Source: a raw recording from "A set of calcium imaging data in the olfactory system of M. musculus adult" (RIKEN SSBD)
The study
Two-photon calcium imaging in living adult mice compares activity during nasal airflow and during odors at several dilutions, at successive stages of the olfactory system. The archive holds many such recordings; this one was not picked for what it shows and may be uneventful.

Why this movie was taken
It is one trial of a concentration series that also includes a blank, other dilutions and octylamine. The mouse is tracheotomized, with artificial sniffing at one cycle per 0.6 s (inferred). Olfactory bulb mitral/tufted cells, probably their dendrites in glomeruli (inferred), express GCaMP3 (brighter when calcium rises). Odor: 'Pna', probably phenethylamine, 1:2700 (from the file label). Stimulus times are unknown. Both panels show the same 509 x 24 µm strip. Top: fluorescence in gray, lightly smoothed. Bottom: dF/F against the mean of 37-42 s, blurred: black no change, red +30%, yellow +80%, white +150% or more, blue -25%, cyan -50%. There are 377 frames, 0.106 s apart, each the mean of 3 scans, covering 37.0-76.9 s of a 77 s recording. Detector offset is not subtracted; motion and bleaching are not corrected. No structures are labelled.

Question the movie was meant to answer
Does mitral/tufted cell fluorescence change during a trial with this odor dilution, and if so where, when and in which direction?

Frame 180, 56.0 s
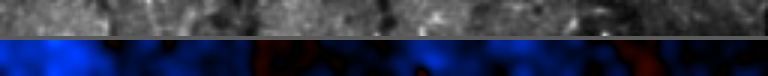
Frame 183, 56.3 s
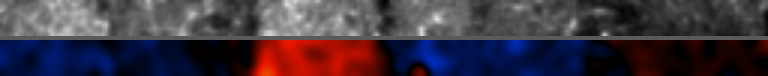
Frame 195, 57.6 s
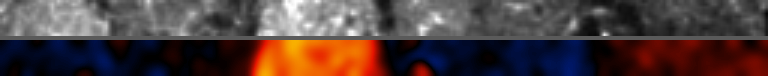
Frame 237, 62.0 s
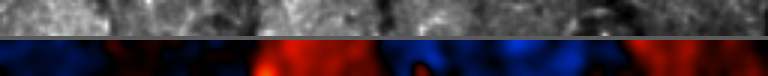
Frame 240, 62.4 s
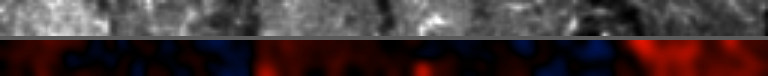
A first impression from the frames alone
Odor moves the responding glomerulus earlier in the sniff cycle. Measured in the notes: the central tufts' faint airflow pulses lag the bright patch by about 0.1 s, but their odor pulses lead it by about 0.07 s. The same shift appears at two other dilutions and not in the blank or octylamine. A larger copy of the airflow pulse would keep its phase, so odor probably recruits sensory axons at a different point of the sniff. Phase coding by mitral and tufted cells is established. The reversal against an internal airflow reference in one glomerulus is the notable part. The faint baseline pulse could partly be contamination or focus change, which would weaken the comparison.

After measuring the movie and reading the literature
Odor shifts one glomerulus earlier in the sniff
In one small region of one mouse's olfactory bulb, the faint pulse that follows each puff of clean air comes slightly later than its neighbors' pulses, but in all three trials with an odor that excites the region its pulse jumps about 0.14 seconds earlier in the sniff, an effect of a kind already described for these cells.

Two tests this claim needs cannot be run: no sensory-axon imaging and no sniff trace exist for these trials, so the proposed cause, earlier recruitment of sensory axons, stays untested.

What is seen is a change of timing. With artificial sniffing every 0.6 s, blocks of dendritic tufts brighten once per sniff but do not peak together. The left tufts peak first, the bright patch about 65 ms later, and the central block another 30-33 ms later with a pulse of only 2.6%. When phenethylamine arrives, the central block brightens strongly, its pulse grows about ninefold, and it leads the bright patch by about 110 ms and the left block by 54 ms. It precedes the bright patch in 8 of 8 odor sniffs, against 3 of 29 before.

The first reader was right about the reversal but not the numbers: the 0.1 s baseline lag is behind the left block, and the odor lead over the bright patch is larger than stated. On a fixed clock the change is -132 ms here, -158 ms at 1:300 and -144 ms at 1:8100, with -18 ms in the blank and -21 ms with octylamine. Those control values slightly exceed their own pre-odor ranges, so some 20 ms may be drift, and the phase does not fully return after odor.

The artefacts tested do not produce it. A scaled copy of the baseline pulse and the averaging of three scans give no shift. Clipping is rare. Removing bleed-through makes the weak baseline lag longer, not shorter. After phenethylamine the central airflow pulse falls to 0.25-0.51 while the bright patch keeps 0.80-0.90, as expected of a partly local pulse, although the left blocks weaken too. An indicator model shortens the lag by 10-25 ms, or 35-55 ms near saturation, which could be part of the shift but not all.

The effect is ordinary for this field. The region that responds to octylamine also advances, by 105 ms, during octylamine. But the far-right region shifts 51-77 ms later as it brightens slowly with phenethylamine, so brightening does not always mean advance. PMC7378796 reports a 62 ms advance in putative mitral cells and relates it to excitation overcoming baseline inhibition; that postsynaptic route and the presynaptic one both fit. The file label points to Fig. 6/S6 of what is, by inference, Iwata et al. 2017, on mechanosensory-based phase coding, which could not be opened; a later paper's summary agrees with that theme. The similar phase across a 27-fold dilution range is probably part of that story. All evidence is one mouse, one field, one trial per condition.

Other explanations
1. Baseline pulse is bleed-through (about 10%). Against: the centre's baseline phase is later than left, bright and right blocks, which no positive mixture of these gives; subtracting 10-50% of the dark strip or the bright patch makes it later still; phase steps at the block's edge; after phenethylamine the centre's airflow pulse falls to 0.25-0.51 while the bright patch keeps 0.80-0.90, and in blank and octylamine the centre keeps 1.09 and 1.06. For: the pulse is only 2.5-3%; subtracting 50% of the bright patch wipes out its meaning (lag 220-277 ms); the left blocks also fall after phenethylamine (0.53-0.74 vs 0.81-0.87 in blank), so the drop is not unique to the centre; out-of-focus dendrites with a late phase cannot be excluded.

2. GCaMP3 kinetics or nonlinearity as the whole cause (about 7%). Modelled with cooperative, calcium-dependent binding and equal drive phase: lag shortens by about 10-25 ms for a large response and 35-55 ms close to saturation, well short of 132-158 ms. Decay constants are 0.35-0.41 s in the centre at odor offset and 0.29-0.46 s elsewhere. The far-right region shifts LATER (+51 to +77 ms) as its fluorescence rises. Part of the shift may still be kinetic; parameters were assumed, not fitted, and the traces were not deconvolved.

3. Pump or valve timing reset (about 3%). Against: left and left2 move only +17 to +33 and -1 to +6 ms in phenethylamine trials; blank centre -18 ms.

4. Postsynaptic release from baseline inhibition rather than earlier axon input: compatible with the description above and about as likely as the presynaptic reading.

5. Motion, clipping, averaging, display (under 2%); breathing is through the trachea (metadata).

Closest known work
PMC7378796 (opened), the nearest paper read: putative mitral cells advance spikes with excitatory odors relative to their own baseline sniff-locking (62 ms); putative tufted cells do not. Same: earlier phase during excitation against an airflow baseline. Differs: patch recordings of single cells, natural breathing, graded with rate; here one whole block shifts by a similar amount at three dilutions. It credits the mitral advance to Fukunaga 2012 and Igarashi 2012 (not opened). Left as new: only the size and near-constancy in this block, in one mouse, which the source paper may already report.
Iwata 2017 (not found in searches, not opened): probable source.
PMC12506969 (opened): one-line summary of Iwata.
PMC8059884 (opened): glomerulus- and odor-specific latencies of glutamate input, ranges like those of sensory axons; no airflow-phase comparison in the passages read.
PMC6597857 (opened): artificial inhalation; clean-air responses too rare to compare latencies.
PMC3610170 (opened): clean-air modulation in non-responding areas; no phase reversal in passages read.
PMC13116878 (abstract only): glomerulus-specific basal activity partly from airflow.

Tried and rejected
Bright patch as sole reference: rejected for 1:300, where its pulse drops to 0.19. Bleed-through: subtraction moves the baseline the wrong way. Clipping, 3-scan averaging, scaled copy: no shift. Indicator model: too small. Centre phase after odor: weak, amplitudes 0.5-5.2 against airflow-off noise 0.9-2.9 in thousandths of display range. Not run: presynaptic or sniff-pressure comparison (no data), deconvolution, scan-line timing, dF/F panel. No searches were left.

